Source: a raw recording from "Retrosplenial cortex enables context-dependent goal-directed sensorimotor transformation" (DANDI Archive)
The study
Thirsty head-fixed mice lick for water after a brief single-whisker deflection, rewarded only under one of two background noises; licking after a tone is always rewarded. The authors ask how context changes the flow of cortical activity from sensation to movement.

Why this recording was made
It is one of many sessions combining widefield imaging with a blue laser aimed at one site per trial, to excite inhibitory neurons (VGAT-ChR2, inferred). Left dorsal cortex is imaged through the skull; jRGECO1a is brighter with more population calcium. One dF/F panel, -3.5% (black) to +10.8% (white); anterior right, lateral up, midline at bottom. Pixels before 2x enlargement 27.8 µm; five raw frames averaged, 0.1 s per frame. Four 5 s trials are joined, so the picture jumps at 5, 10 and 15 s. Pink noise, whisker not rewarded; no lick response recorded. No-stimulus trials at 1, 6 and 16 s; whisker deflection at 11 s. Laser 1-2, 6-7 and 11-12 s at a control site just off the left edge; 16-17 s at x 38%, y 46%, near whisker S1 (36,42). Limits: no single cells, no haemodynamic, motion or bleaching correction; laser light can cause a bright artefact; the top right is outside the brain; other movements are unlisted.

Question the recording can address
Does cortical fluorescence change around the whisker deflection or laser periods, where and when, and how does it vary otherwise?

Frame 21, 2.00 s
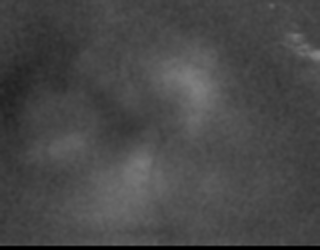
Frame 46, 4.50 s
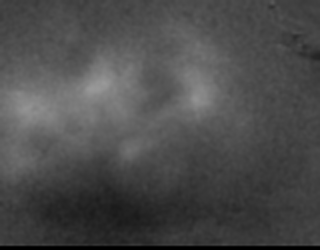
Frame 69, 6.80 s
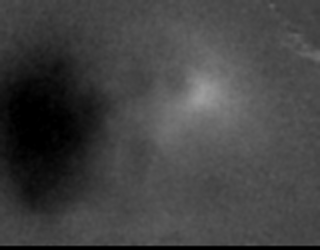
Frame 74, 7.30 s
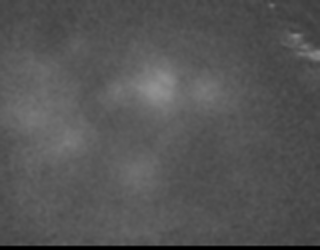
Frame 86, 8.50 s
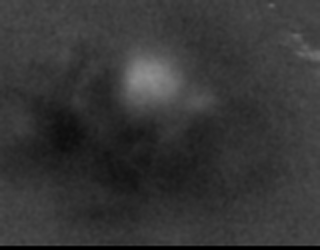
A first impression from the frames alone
The control laser is not neutral: posterior cortex is held low in all three control periods and released after offset. Seen: posterior tissue is below baseline for most of 1-2, 6-7 and 11-12 s, very deeply at 1.1 and 6.8 s, and recovers within about 0.3 s of offset. Two of these trials had no whisker stimulus. Spontaneous collapses without light are usually shorter here or lie elsewhere. Known: driving VGAT-ChR2 neurons silences nearby pyramidal cells and can reduce activity beyond the light. Inference: the site used as a control may partly inhibit visual or parietal cortex, or the mouse may see the light, so comparisons with it could be biased.

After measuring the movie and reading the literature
Laser parked off-brain: posterior cortex still dims
In all three trials of one mouse's recording in which the blue laser was parked just off the back edge of the image as a "no effect" control, the nearby back part of the cortex dimmed for the second of light and recovered within about 0.3 s, perhaps because stray light switched on inhibitory neurons there; other mice showed this weakly or not at all.

In this experiment half the optogenetic trials are reference trials: the blue beam is moved off the brain, and the others are judged against them. The paper calls them "non-stimulated". The tests that would settle the cause, many no-lick control trials and jRGECO1a mice without ChR2 under the same beam, cannot be run here. The repeat in other mice could, and it is weak.

What is seen: in 3 of 3 control-laser trials, posterolateral cortex loses fluorescence in the first 0.1 s of light, stays low for the second, and crosses back above zero within about 0.3 s. Two trials had no stimulus and none had a lick response. The dips are -2.7, -3.2 and -2.5% against the flanks; the anterior comparison area gives +0.9, +0.5 and -0.5%. The true laser time is the deepest of 31 shifts, and neither 33 unlit windows in these trials nor 186 in this mouse's no-laser recording reach the shallowest dip. Nearer the midline the effect is smaller and overlaps unlit dips, so I narrow the claim to posterolateral cortex. Fourth-trial swings without light can be as large.

Averaging five frames or subtracting a fixed percentile could not create laser timing. Choosing four consecutive trials could flatter it.

On cause, laser at far anterior sites gave no posterior fall at onset in 2 of 2 no-stimulus trials, and the tdTomato mouse shows none in 2 of 2 control trials. The latter argues against an optical artefact but lacks both ChR2 and calcium sensing. Direct light brightens jRGECO1a, the wrong sign. Stray light exciting ChR2 in inhibitory neurons fits best, but it is untested: genotype is inferred and the beam position is not given. Visual excitation by the light (PMC11543908) has the opposite sign; chance and movement remain open.

Against a general claim: another session of this mouse repeats the onset fall (1 of 1, -1.15%), PB188 weakly in 1 of 2, PB187 not (0 of 1). All four trials included licking, and unlit lick trials also bring later posterior falls. Before the lick, unlit events in this mouse show no comparable step (-0.25 to +1.11%). A 1-s test in the second session did not separate the control laser from other trials.

The nearest paper opened, PMC6892606, shows photoinhibition spreading a millimetre or more from on-brain light. What is left as new is an apparent instance at an off-brain control site, in one mouse. I found no report of it in the source text; the Fig 4C caption says control images are shown, which I could not view. A bias in the paper's conclusions is not shown.

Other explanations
1. Spontaneous or state-related dips falling by chance in the laser windows (about 0.15). For: n=3, large swings in this mouse, weak repeat elsewhere. Against: deepest of 31 shifts; 0 of 33 unlit windows in these trials and 0 of 186 in the no-laser movie as deep. 
2. The mouse sees the light or is aroused (about 0.12). For: stray blue light drives visual cortex without opsin (PMC11543908); a strip near x 15%, y 62% stays bright in trials 2-3. Against: that response is excitatory; 2 far-site laser trials show no fall at onset, though light at the eye may differ by site. 
3. Unlisted movement or trial-linked suppression (about 0.08). For: with no laser this mouse shows posterior/lateral falls after the tone and the second whisker trial, with licks. Against: before the lick those unlit events step only -0.25 to +1.11%; two of the three trials here had no stimulus. 
4. Blood volume, camera or light artefact, or data processing (about 0.05). For: no haemodynamic correction. Against: onset within 0.1 s, none in tdTomato, photo-activation has the opposite sign.

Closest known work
Nearest opened: PMC6892606 (opened): blue-light photoinhibition in VGAT-ChR2 mice spreads 1 mm or more beyond the light. Same proposed mechanism; differs in that light is on the cortex and spikes are measured. What is left as new: an apparent instance at an off-brain control site, in one mouse. PMC13313688 (source, opened): reports local and widespread inhibition by on-brain light; treats the off-brain site as no stimulation. PMC11543908 (opened): laser light excites visual cortex in opsin-free mice; opposite sign. PMC4686123 and PMC12857275 (abstracts only): retinal off-target activation and how to avoid it. PMC8324299 (searched within): inactivation mapping with widefield; no passage on off-brain control light found.

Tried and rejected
Clipping (0.4% of edge pixels). Trial joins: the first circular-shift test wrapped across them, so its p about 1e-4 is dropped for the non-wrapping test (independent shifts p 0.0005, optimistic because windows overlap). Global darkening: anterior ROI does not fall. Photo-activation: wrong sign. Processing: five-frame averaging and a fixed per-pixel 25th percentile cannot make a drop locked to the laser; four consecutive trials were excerpted, so selection cannot be excluded, and the authors' dF/F baseline was not checked. Rejected claims: that medial visual/parietal cortex is as clearly affected; that lick-trial repeats are clean evidence; that spontaneous dips elsewhere are always smaller (trial 4); rebound above baseline. In rec_16214015 a 1-s dip test was uninformative: far-site (-0.87), control (-0.82) and other-site trials (-0.94, -1.51%) all dip by it, so it does not separate the control laser there.

